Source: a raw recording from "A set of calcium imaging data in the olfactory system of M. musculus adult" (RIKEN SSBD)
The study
In vivo two-photon GCaMP imaging of olfactory sensory neurons (OSNs), their axon terminals in glomeruli, and mitral/tufted cells, comparing activity during nasal airflow (natural breathing, artificial sniffing or continuous flow) and during odors at several dilutions.

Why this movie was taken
It is one trial of many in a series on mechanosensory (airflow) responses, not chosen for what it shows, so it may be uneventful. It films OSN cell bodies in the olfactory epithelium of a living mouse; GCaMP (variant not recorded) brightens when calcium rises. The site and an unnamed odor are inferred from the folder name 'OE_odor'. Artificial sniffing is inferred at one cycle per 0.6 s. Stimulus times are not recorded; odor onset near 49 s is inferred from sampled trials of the series. Both panels show the same 509 x 24 µm strip, 0.66 µm per pixel. Top: gray fluorescence, lightly smoothed. Bottom: dF/F against the 42-47 s mean, 3 µm blur: black no change, red +18%, yellow +48%, white +90% or more, blue -15%, cyan -30%. 282 frames, 0.106 s apart, each averaging 3 scans, cover 30.0-59.8 s of a 60 s recording. There is no motion or bleaching correction; airflow may move the tissue.

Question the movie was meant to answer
Does fluorescence in OSN cell bodies change during artificial sniffing or the probable odor period, and if so when and in which cells?

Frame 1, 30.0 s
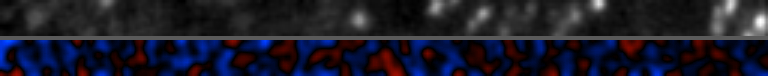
Olfactory sensory neurons are bipolar cells packed into the olfactory epithelium. Each sends a dendrite to the mucus surface, where its cilia carry usually one type of odorant receptor, and an axon to a glomerulus in the bulb. From other work, a bound receptor acts through Golf and adenylyl cyclase III to raise cAMP, which opens CNG channels. Calcium enters the cilia, chloride leaves through TMEM16B, and the depolarised soma fires and admits calcium through voltage-gated channels, which somatic GCaMP should report. Some of these neurons also respond to airflow pressure, apparently through the same cAMP cascade. The trial therefore asks whether sniff-like flow alone, and then probably an odor near 49 s, raises calcium, and in which cells.

At 30 s the strip shows no organised response. A few compact, soma-sized bodies stand out, grouped toward one end with dimmer tissue between, but steady brightness may reflect GCaMP expression or depth as much as resting calcium. The dF/F map is a fine mosaic of weak rises and falls that do not follow these bodies, as expected from noise and slight tissue movement. Calcium thus seems close to the later 42–47 s reference, although one frame cannot reveal sniff-locked modulation or show whether artificial sniffing has begun.

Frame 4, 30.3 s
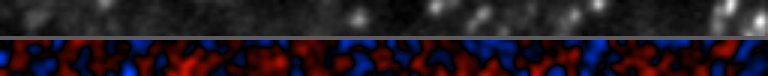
The sensory neurons show no resolvable calcium response over this third of a second, about half of one inferred sniff cycle. The bright somata keep their positions, and until the last frame the patches of rise and fall rearrange without settling on any cell. A soma whose voltage-gated channels had admitted calcium should stay bright for several frames, because GCaMP typically decays over hundreds of milliseconds.

At 30.3 s, weak rises spread through the dim tissue along the whole strip at once. The bright bodies do not share one direction: the isolated mid-strip soma and the bright soma at the far edge of the cluster dim, while another cluster soma and one near the dense end brighten. Many neurons could in principle rise together if airflow drove them weakly, but opposite changes in neighbouring somata fit a slight change of focus as the epithelium moves better than shared calcium entry. Only a repeat every 0.6 s, centred on the same cells and independent of such movement, would point to sniff-locked calcium entry.

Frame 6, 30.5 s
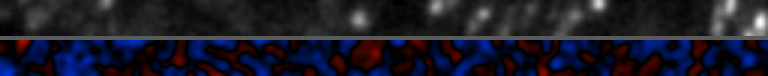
The sensory neurons still show no calcium event that can be assigned to cells. The weak excess of rises in dim tissue continues through 30.4 s and has given way to small falls along most of the strip by 30.5 s, so it lasted only about 0.2 s. GCaMP signals in many separate neurons would be unlikely to drop together within about 0.1 s, because calcium must be cleared and the indicator must release it. The soma at the far edge of the cluster, which had dimmed during the rise, recovers as the dim tissue falls. A brief focus shift as the epithelium moves fits both changes.

One isolated soma near mid-strip goes against the trend, with a weak rise over its body at 30.5 s. It was low or unchanged just before, so this could be early calcium entry, but one frame at this amplitude is within the flicker. Persistence over the next few frames would be needed.

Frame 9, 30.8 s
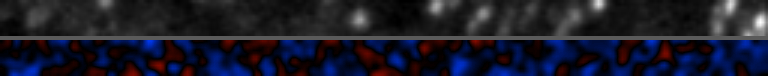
The sensory neurons remain without a detectable calcium response, and the candidate from the last note is not supported. The isolated mid-strip soma loses its weak rise at 30.6 s, and only partial, shifting patches of rise overlap it at 30.7 and 30.8 s, while its raw fluorescence hardly changes. Calcium entering during a burst of spikes should lift the whole cell body and then decay smoothly with GCaMP, so this on-and-off pattern is more probably noise.

Across the epithelium, rises and falls are mixed at 30.6 and 30.7 s, then small falls predominate again at 30.8 s. The two low moments are about 0.3 s apart, half the inferred sniff cycle, and they span dim tissue as well as somata. That gives no support for sniff-locked calcium entry, although small tissue movements could contribute. The clustered somata also hold steady, so any airflow-driven calcium change here is below what single frames can resolve.

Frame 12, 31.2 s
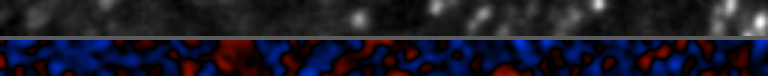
The sensory neurons still show no clear calcium response, although about two inferred sniff cycles have now passed. The clustered somata hold their fluorescence. The broadest rise, in dim tissue between the isolated mid-strip soma and the sparse end at 31.2 s, is absent as a coherent patch at 31.1 s and matches no distinct cell body. A brief rise over a dim soma near that end at 31.1 s is also gone by the next frame, too quickly for typical GCaMP decay.

Weak rises keep overlapping the isolated soma, but they are uneven, spill beyond the cell and stay within its usual flicker of about 4%, so they do not show higher calcium. Falls remain somewhat more common across the strip from 30.8 to 31.2 s, without an obvious sniff-paced rebound. That fits noise or a slow focus offset better than rhythmic calcium entry.

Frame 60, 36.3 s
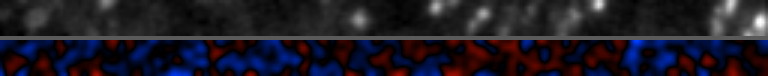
The sensory neurons still show no calcium response that can be assigned to cells after a further five seconds, but the epithelium that holds them is being moved rhythmically. A brief rise sweeps the dim tissue at about 31.4, 32.7, 33.8, 34.9 and 36.0 s, a spacing of about 1.15 s. Each pulse lasts only 0.1–0.3 s, and the same somata change in the same direction each time: the isolated mid-strip soma and the soma at the cluster's far edge dim, while one cluster soma and one near the dense end brighten.

Fixed opposite signs in neighbouring cells, reversing faster than GCaMP typically decays, fit a repeated focus shift rather than calcium entry. The spacing is nearly two sniff cycles but not a stable multiple of 0.6 s, so the mouse's own breathing is the likely cause, though no breathing record exists. Anesthetised mice in other work breathe faster, near 1.6–1.9 Hz [PMC6045664], so this rate would be slow.

Between pulses, the bright somata keep nearly the same fluorescence as at 31.2 s, with no sign of calcium building up or of a falling baseline. Weak rises linger at 36.3 s around part of the clustered somata, but they run across cells and the tissue between them, so a small airflow response there remains unproven.

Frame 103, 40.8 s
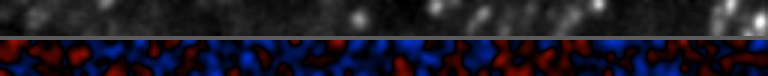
The sensory neurons again show no sustained calcium response, while the breathing-like movement of the epithelium continues. Brief rises spread through the dim tissue at about 37.2, 38.2, 39.2 and 40.2 s, about one second apart. At 40.2 s the rise covers nearly the whole strip, slightly stronger than at 36.0 s. Meanwhile the isolated mid-strip soma and the bright soma at the cluster's far edge dim, and a bright soma near the dense end brightens. By 40.4 s the rise has gone and both dimmed somata have largely recovered.

Calcium entry through voltage-gated channels should brighten somata and fade with GCaMP's slower decay. Loss from some bodies, gain in others and gain between them, in the same arrangement at each pulse, instead suggests that the epithelium briefly shifts in depth, carrying some labelled cells out of focus and others in. No comparable rise appears one inferred sniff cycle later, at 40.8 s, and the next breath-like pulse is not yet due. The bright somata otherwise match their 36.3 s state, with no sign of calcium accumulating during this interval.

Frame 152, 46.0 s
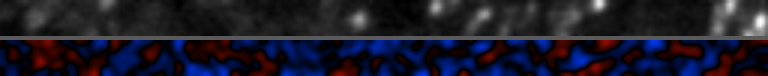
The sensory neurons hold a steady calcium baseline as the probable odor period approaches. The isolated mid-strip soma and the clustered somata match their 40.8 s fluorescence, so about nine more inferred sniff cycles have produced no visible calcium accumulation or rundown.

Breath-like pulses still cross the dim tissue at about 41.3, 42.5, 43.6, 44.6 and 45.8 s, each reversing faster than GCaMP typically decays. The last spreads at 45.7–45.8 s, breaks up by 45.9 s and is replaced by falls at 46.0 s. Beneath them, the record since 30 s carries a weaker ripple in dim tissue, about a sixth as large, with a period of 0.60 s, matching the inferred artificial sniff. The ripple changes the somata in largely the same arrangement as the breath-like pulses, with some dimming as others brighten, so airflow is probably moving the tissue slightly. Once that shared movement is allowed for, no soma shows a clear 0.6 s calcium change.

These frames fall inside the 42–47 s reference, so any constant airflow-driven elevation already present would be hidden.

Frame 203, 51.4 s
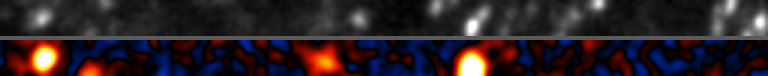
A few olfactory sensory neurons are now in a strong, sustained calcium response, the first that clearly belongs to cells. A soma beside an oblique profile in the cluster, inconspicuous at 46.0 s, begins to rise at about 48.4 s and passes +90% at its core by about 49.2 s. A soma near the sparse end starts at about 48.9 s and reaches roughly +90% by 50.7 s. Relative to rest, the cluster responder's raw rise is well over half again as large by 51.4 s, so the shared display ceiling hides a clear difference. Dim tissue beside the isolated mid-strip soma, probably a cell partly out of focus, rises from about 49.0 s to near +30%, and a source at the strip's edge rises from about 49–50 s to about +25%.

The isolated soma and most bright cells stay near baseline, so tissue movement cannot explain this. The timing and selectivity fit odor binding receptors that only some neurons express, with cAMP signalling driving spikes and somatic calcium entry. Staggered onsets and slopes could reflect receptor affinity or odor arrival at each patch of epithelium.

All four sources climb for more than a second, so calcium entry still outpaces clearance as they rise. Breath-like pulses continue at about 46.9, 48.1, 49.3 and 50.5 s, and the last coincides with a brief dip in the sparse-end soma. No clear sniff-paced steps appear in the rise, though slow GCaMP decay could smooth them.

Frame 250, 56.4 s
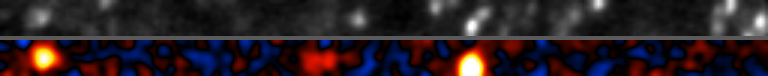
The responding olfactory sensory neurons reach their peak early in this interval, and their calcium then partly subsides. The sparse-end soma is brightest near 52 s and falls from display saturation, left at about 54.5 s, to about +70% by 56.4 s. The dim source beside the isolated soma peaks earlier, near 51.5 s at about +30%, and drops to roughly 10–15%, while the one at the strip's edge falls from about +25% to about +10%. The cluster responder levels off around 52 s. It stays beyond the dF/F display range, but its raw rise is already about a fifth below that plateau.

Neighbouring non-responders keep their fluorescence, which argues against bleaching or a general focus shift. Because GCaMP typically decays within about a second, calcium entry is probably continuing at a reduced rate. Adaptation is one explanation: in other work, calcium–calmodulin lowers the cAMP affinity of CNG channels [PMC4140790], and phosphodiesterases remove cAMP. Alternatively, odor delivery has ended and residual odor is washing out; the unrecorded offset leaves this open.

The responders' small fluctuations between 55.2 and 56.4 s show no consistent 0.6 s rhythm, breath-like pulses continue in the dim tissue, and no new cell is recruited.

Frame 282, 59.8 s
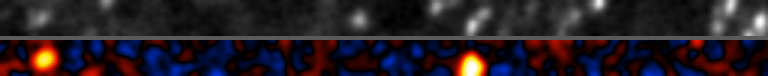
The responding olfactory sensory neurons continue a slow, uneven calcium decline, and at least two are still clearly elevated when the movie ends. The cluster responder stays near +90% at its core, but its raw rise is now little more than half of its plateau. The sparse-end soma slips to about +55%, the source at the strip's edge keeps about +10%, and the dim source beside the isolated soma sinks nearly into the flicker. Fading over seconds, slower than typical GCaMP decay, suggests that spiking is weakening rather than stopping abruptly. Adaptation or lingering odor could explain this, and receptors with different odor affinities could make cells fade differently.

At 59.3–59.4 s, weak rises spread through dim tissue while the sparse-end soma dips, and it recovers by 59.5 s. Similar pulses occur at about 57.4 and 58.3 s, so this is the breath-like movement again rather than sniff-driven calcium.

Overall, a few neurons responded selectively around the probable odor period, while somatic calcium showed no resolvable sniff-locked change.

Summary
Olfactory sensory neurons turn odorant binding into spikes: in other work, receptors raise cAMP, channels in the cilia depolarise the cell, and voltage-gated channels admit calcium into the soma, which GCaMP should report. From 30 to about 48 s, no soma shows a sustained calcium change. Brief pulses cross the dim tissue about every 1.1 s throughout the movie (intervals 0.95–1.27 s), and the same somata brighten or dim each time. They reverse too fast for typical GCaMP decay and drift against the 0.6 s sniff, so movement in depth, probably from breathing, is the likely cause.

Calcium in the cluster responder starts rising near 48.4 s and exceeds +90% at its core by about 49.2 s. The sparse-end soma follows from about 48.9 s, and two weaker sources from about 49–50 s, while most bright neurons stay near baseline. This selectivity fits odor activation of neurons carrying particular receptors. The responses peak near 51–52 s, then subside over seconds, probably through adaptation or odor washout. The weaker sources fade most in absolute terms, one almost into the flicker, but two somata remain clearly elevated at 59.8 s.

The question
The movie answers this partly. During the probable odor period, fluorescence clearly rises in two somata, the cluster responder and the sparse-end cell, and more weakly in two dim sources. The first onset, near 48.4 s, slightly precedes the inferred 49 s. The same four sources respond in three further trials of this strip, the cluster responder starting at 48.4–48.7 s, so the response is reproducible. The odor is the likely cause, but without a stimulus record or odor-free control, delayed airflow activation cannot be excluded.

For artificial sniffing, a weak 0.60 s ripple runs through the dim tissue before and during the odor period, and in the other trials too. Its spatial pattern largely matches the breath-like movement, so it probably shows airflow shifting the tissue. After allowing for that movement, no soma before the odor has a clear 0.6 s modulation; one of about 4% would have been detected, but 1–2% could be missed. A constant airflow-driven elevation would remain hidden.

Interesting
1. The cluster responder passes +90% within about 0.8 s, keeps climbing to about 52 s and stays high for over 10 s. Calcium entry probably continues despite adaptation, although display saturation hides its true peak. I am confident of the persistence, not its cause. Recorded odor timing, with raw traces for brief and long pulses, would separate adaptation from washout.

2. The responders fade unequally: at the end, the dim source beside the isolated soma keeps about a fifth of its peak, the sparse-end soma about two fifths and the cluster responder up to about 57%. The same ranking of these three recurs in the other trials, so chance focus drift is unlikely. Receptors may differ in affinity or cells in adaptation, but background and indicator saturation could contribute. Repeated dilution series with motion correction would test it.

3. The strongest responders were inconspicuous at rest, whereas most bright somata stayed unresponsive. Resting brightness may therefore reflect GCaMP expression, depth or cell health more than odor readiness. The contrast is clear here, but few cells responded. An odor panel followed by forskolin would show whether the bright cells have other receptors or lack a working cAMP cascade.

